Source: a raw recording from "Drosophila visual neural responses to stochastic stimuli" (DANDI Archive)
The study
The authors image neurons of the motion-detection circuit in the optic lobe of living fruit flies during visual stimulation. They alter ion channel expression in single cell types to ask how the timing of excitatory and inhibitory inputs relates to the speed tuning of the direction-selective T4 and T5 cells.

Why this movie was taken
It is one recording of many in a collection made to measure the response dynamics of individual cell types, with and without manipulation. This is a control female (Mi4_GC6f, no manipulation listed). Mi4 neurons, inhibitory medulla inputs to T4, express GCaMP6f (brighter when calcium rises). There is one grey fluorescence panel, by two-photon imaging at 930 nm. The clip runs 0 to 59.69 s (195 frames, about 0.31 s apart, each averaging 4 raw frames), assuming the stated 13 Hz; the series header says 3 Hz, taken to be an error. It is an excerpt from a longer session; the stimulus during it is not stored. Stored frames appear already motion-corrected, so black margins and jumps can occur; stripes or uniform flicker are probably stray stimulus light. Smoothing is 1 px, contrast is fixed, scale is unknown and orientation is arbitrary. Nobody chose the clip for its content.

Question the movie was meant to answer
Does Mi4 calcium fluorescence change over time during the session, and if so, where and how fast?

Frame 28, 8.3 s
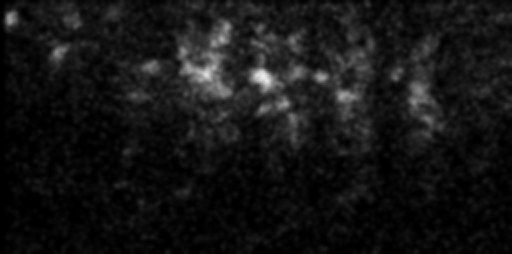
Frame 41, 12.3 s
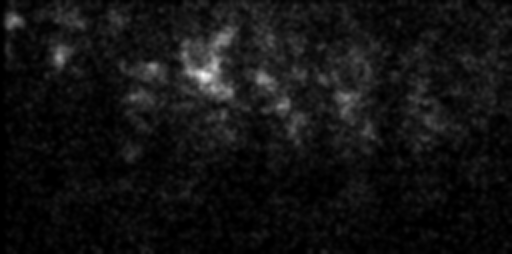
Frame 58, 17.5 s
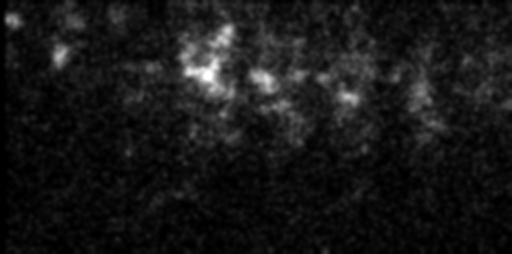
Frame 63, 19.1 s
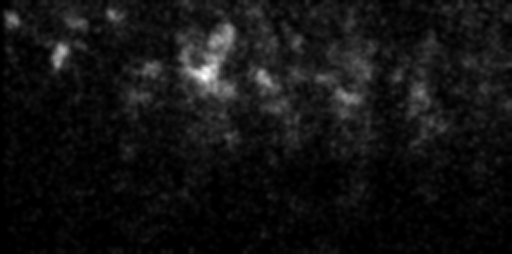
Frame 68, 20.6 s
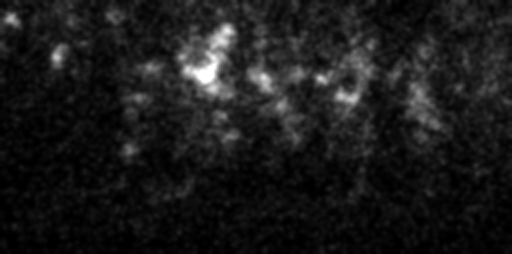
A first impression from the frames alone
Small processes beneath the fork appear to follow the ten-second band cycle although the fork does not. Faint spots recur at nearly the same two places below the fork in many band-high frames (10.2, 17.5, 18.5, 20.6, 22.2, 27.4, 28.9, 30.5, 48.0 s; one of them at 40.0 and 51.1 s). They are absent or much weaker in most band-low frames (2.5, 4.9, 13.5, 15.1, 33.8, 44.3, 52.6, 56.0 s). The notes treat the whole forked column as outside the cycle. If the spots really cycle, that column probably does receive the shared drive. The fork would then be a different cell, layer or compartment with its own activity, or would have too high a baseline to show modulation. A focus shift locked to the cycle is the main alternative: faint spots also appear at 16.9, 23.7 and 45.8 s.

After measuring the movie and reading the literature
Faint spots and part of fork share cycle
In one living fly, two faint spots beneath a bright forked nerve process brighten about every ten seconds along with their neighbours, but so does at least part of the fork, so the picture is of one column taking part unevenly rather than a cycling part and a silent part.

Mi4 cells are inhibitory columnar neurons that feed T4; electron microscopy shows each confined to one column (PMC5435463). In this control fly a band of labelled processes brightens every ten seconds. The first reader proposed that two faint spots below a bright fork follow the cycle while the fork does not, making the fork a separate cell or compartment, or too bright to show modulation.

Several tests that would settle this cannot be run: there is no structural marker, axial position, single-cell label or stimulus log, and the clip holds six cycles from one fly.

The contrast with the fork came out against the reader. With diffuse column light removed, two of four fork parts, tip (13.6%) and tail (7.1%), have a clear ten-second component. The stem and left arm do not, but both correlate weakly with the band, and the arm reaches 8.8% once displacement is regressed out. The fork takes part unevenly.

The spots themselves hold up: both carry 25-28% modulation and are brighter at band-high in six of six cycles, the upper one marginally by the strictest null (p = 0.047). The flare at 20-24.5 s does not explain it. They are not unusual: half of brightness-matched regions follow the band as closely. The listed frames were the better examples.

Focus remains the chief doubt. The image moves with the cycle, and fork-core sharpness falls slightly as the band rises. Yet with displacement and these proxies regressed out, the spots keep 25-27%, and the off-cycle displacement slope predicts a change of the wrong sign. A neighbouring chain that seemed to dim in antiphase proved unreliable. Averaging four raw frames passes only 2-4% of frequencies that could alias to this period.

Whether spots and fork are one cell is undecided. They share activity beyond the band with the fork tail (0.37, 0.50), unlike nearby varicosities, but less without the flare (0.26, 0.29). High baseline does not generally suppress modulation, though it could hide some in the stem.

Three of five other movies show a similar leading period, one is motion-confounded and one nearly lacks it. A stimulus schedule is the likely cause, by inference only. The nearest work opened reports layer-dependent calcium response amplitude in columnar C2/C3 cells (PMC13211874); what is left here is one uneven Mi4-labelled column. The source paper could not be opened. The finding is a modest correction to the notes: the forked column does take part in the cycle.

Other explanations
1. Cycle-locked axial shift as the main cause, about 15%. For: lateral motion locked to the cycle; fork-core sharpness covaries with the band. Against: spot amplitude survives displacement and focus proxies; fork pattern similarity does not vary with the band (r = -0.09, p = 0.51). An adjacent chain that dims at band-high looked like focus evidence, but it is not reliable (p = 0.44) and its correlation vanishes after displacement regression (r = 0.02).
2. Bleed-through from fork or neuropil as the whole cause, about 5%. For: diffuse column light cycles by 9 raw units. Against: after subtraction the spots keep 34 and 28; 11-14% remains after regressing out stem and tip.
3. Spots and fork are different cells, about 25% (compatible with the main explanation). For: unequal cycle amplitude; without the flare spot-stem correlation given the band is only 0.10-0.11. Against: spots correlate with the fork tail given the band (0.37, 0.50; 0.26, 0.29 without the flare) while neighbouring varicosities are near zero. Not decided.
4. High resting brightness hides the fork's modulation, about 15% for stem and arm. For: the stem's absolute amplitude (9 raw, CI -21 to 38) overlaps the spots'. Against, for the whole fork: the bright tip cycles clearly; brightness barely predicts relative amplitude (Spearman -0.13 here, 0.01-0.06 in three other movies).
5. Stray light or chance, below 3%: background r = 0.02.

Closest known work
Nearest: PMC13211874 (opened by passages). GCaMP6f in columnar C2/C3 neurons; flash responses were larger in medulla layer M1 than in other layers. Same: unequal calcium amplitude between arbors of a columnar visual cell type. Differs: C2/C3 not Mi4, known flashes, no ten-second cycle. Left as new: only one uneven Mi4-labelled column in one fly.
PMC8891015 (opened by passages): Mi4 membrane potential follows luminance positively. Same: Mi4 is stimulus driven. Differs: voltage, no subcellular comparison.
PMC5435463 (opened by passages): Mi4 is unicolumnar with arbors in M10 and/or other layers. Same: makes one-cell, several-depth spots plausible. Differs: anatomy only.
PMC8371135, PMC11450186 (abstract openings only): contrast opponency and luminance gain control; related physiology only.

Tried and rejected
Spots as noise: unlikely by two nulls, 6 of 6 cycles and frequency ranking, though the upper spot is marginal by random phase (p = 0.047).
Carried by the 20-24.5 s flare: rejected.
Lateral displacement as cause: rejected.
Fork wholly outside the cycle: rejected. My own first wording, stem and left arm flat: withdrawn after a check.
Antiphase chain: seen in the 10-s fit but not reliable against random phase, and gone after displacement regression.
High baseline as a general rule: not supported.
Lag of the fork column behind the band: bootstrap intervals overlap for most structures, no claim.
Cycle phase between movies: not attempted, period error too large.
The first multi-trace script failed on a library argument and was rerun.

